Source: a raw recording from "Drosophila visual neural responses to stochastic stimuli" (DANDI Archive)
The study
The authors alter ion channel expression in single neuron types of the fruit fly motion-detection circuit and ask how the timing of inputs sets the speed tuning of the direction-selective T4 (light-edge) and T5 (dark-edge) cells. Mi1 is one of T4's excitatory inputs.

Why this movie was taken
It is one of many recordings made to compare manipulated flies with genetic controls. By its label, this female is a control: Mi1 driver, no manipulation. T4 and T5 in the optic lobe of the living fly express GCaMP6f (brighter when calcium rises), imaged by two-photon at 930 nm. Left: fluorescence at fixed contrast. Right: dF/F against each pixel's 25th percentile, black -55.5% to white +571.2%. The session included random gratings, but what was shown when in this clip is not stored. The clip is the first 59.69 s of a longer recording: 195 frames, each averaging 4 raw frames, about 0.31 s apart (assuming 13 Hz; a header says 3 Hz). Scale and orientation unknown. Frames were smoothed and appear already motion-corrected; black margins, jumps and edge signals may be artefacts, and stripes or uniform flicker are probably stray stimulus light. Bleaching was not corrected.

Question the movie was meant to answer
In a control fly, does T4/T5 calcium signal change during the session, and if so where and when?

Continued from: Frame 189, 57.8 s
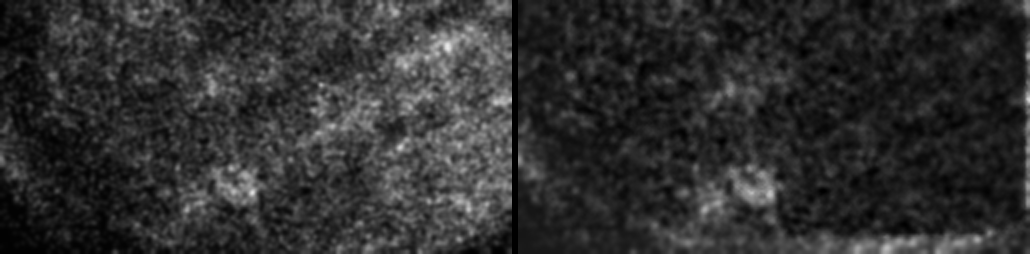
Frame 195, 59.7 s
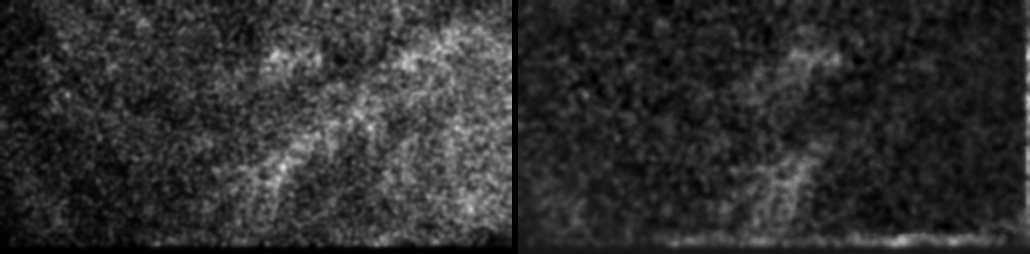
T4/T5 calcium peaks in the main band and then subsides as the weak activity creeps toward the strongly labelled neuropil. The 57.8 s clumps persist for about two seconds, supporting a real response. At 58.2 s the flank-side clump is bright and faint signal extends inward; by 58.5 s that clump dims while two spots in the main cluster peak. The cluster weakens through 59.4 s, leaving oblique streaks slightly further in at 59.7 s. The patch above fades, then reappears further inward.

This order fits inward handover between neighbouring columns, as at 8–11 s and 34 s. The tissue keeps nearly the same position from 57.8 s, so drift explains little of it, although focus change could affect the final streaks. Waning drive probably reduces calcium entry, with GCaMP6f following.

Over the clip, responses begin each time the background light changes. It rises from about 8, 33 and 57 s and falls from about 21.5 and 45.5 s, and the steady stretches between are quiet. Activity is therefore most likely driven by light and dark edges, T4 answering the first and T5 the second, rather than spontaneous. The stimulus record is still needed to establish speed tuning or the role of Mi1.

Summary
T4 and T5 turn the order of neighbouring columnar inputs into direction-selective depolarization. Calcium then enters through voltage-gated channels and GCaMP6f reports it. Here the T4/T5 processes stay near rest for about 8 s, then respond in five episodes. Each accompanies a change in a uniform background that adds equally to labelled and unlabelled tissue, probably stray screen light.

As the background rises (8–11 s), calcium climbs in the main band and a patch outside the flank, then in the flank and upper patch, and lastly in the strongly labelled neuropil (13–15.5 s). As it falls (from 21.5 s), activity passes from flank to main band to strongly labelled neuropil (23.4–27 s). It rises again from 32.6 s: main band, strongly labelled neuropil, then the flank sweeping outward (33–35.5 s). It falls again from 45.5 s: strongly labelled neuropil (44.9 s), middle, then flank sweeping outward (47–48 s). A third rise restarts the main band at 57 s.

Probably light edges drive T4 and dark edges drive T5 (as in PMC5582866), and calcium is cleared behind each edge. Tissue shifts accompany several episodes but do not reproduce them at rest.

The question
Yes: T4/T5 calcium changes, locally and in episodes locked to the stimulus. The main band responds at 8–13, 24.5–25.5, 33–35 and 57–60 s; the flank at 11–13, 23–25, 35 and 47–48 s; the strongly labelled neuropil at 13–15.5, 25–27, 34–35 and 45–49 s, gaining roughly 40–60% over rest. Frames at 0.0 and 43.7 s show rest, the first with a dark and the second with a lit background. Two other control flies show the same background changes within about a second and respond in the same epochs, which ties the activity to the stimulus. Because the stimulus itself is not stored, the movie cannot show its direction or speed, and without a manipulated fly it cannot show Mi1's contribution.

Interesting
1. The flank's activity moves inward at 12 and 24 s but outward at 35 and 47 s. Both the light and the dark response of one cycle run one way, and both of the next run the other, so the edges probably changed direction between cycles. Which layers or subtypes respond is unknown. The reversal is fairly secure. Test with timed edges and layer markers.

2. The patch outside the flank responds at all three light increments but at neither decrement, while main band and flank respond to both. It may hold only T4, for instance T4 dendrites in the medulla, and the other bands T4 and T5 terminals together. A similar patch in one other control behaves the same way. Confidence is moderate. Test by labelling T4 or T5 alone.

3. The bright background lasts for about ten seconds in each cycle with almost no calcium. T4/T5 thus ignore steady light and answer its change or motion. Confidence is high for the silence, moderate for the cause, since the screen's pattern is not known. Test by comparing a static grating, a uniform flash and a moving edge of equal brightness.

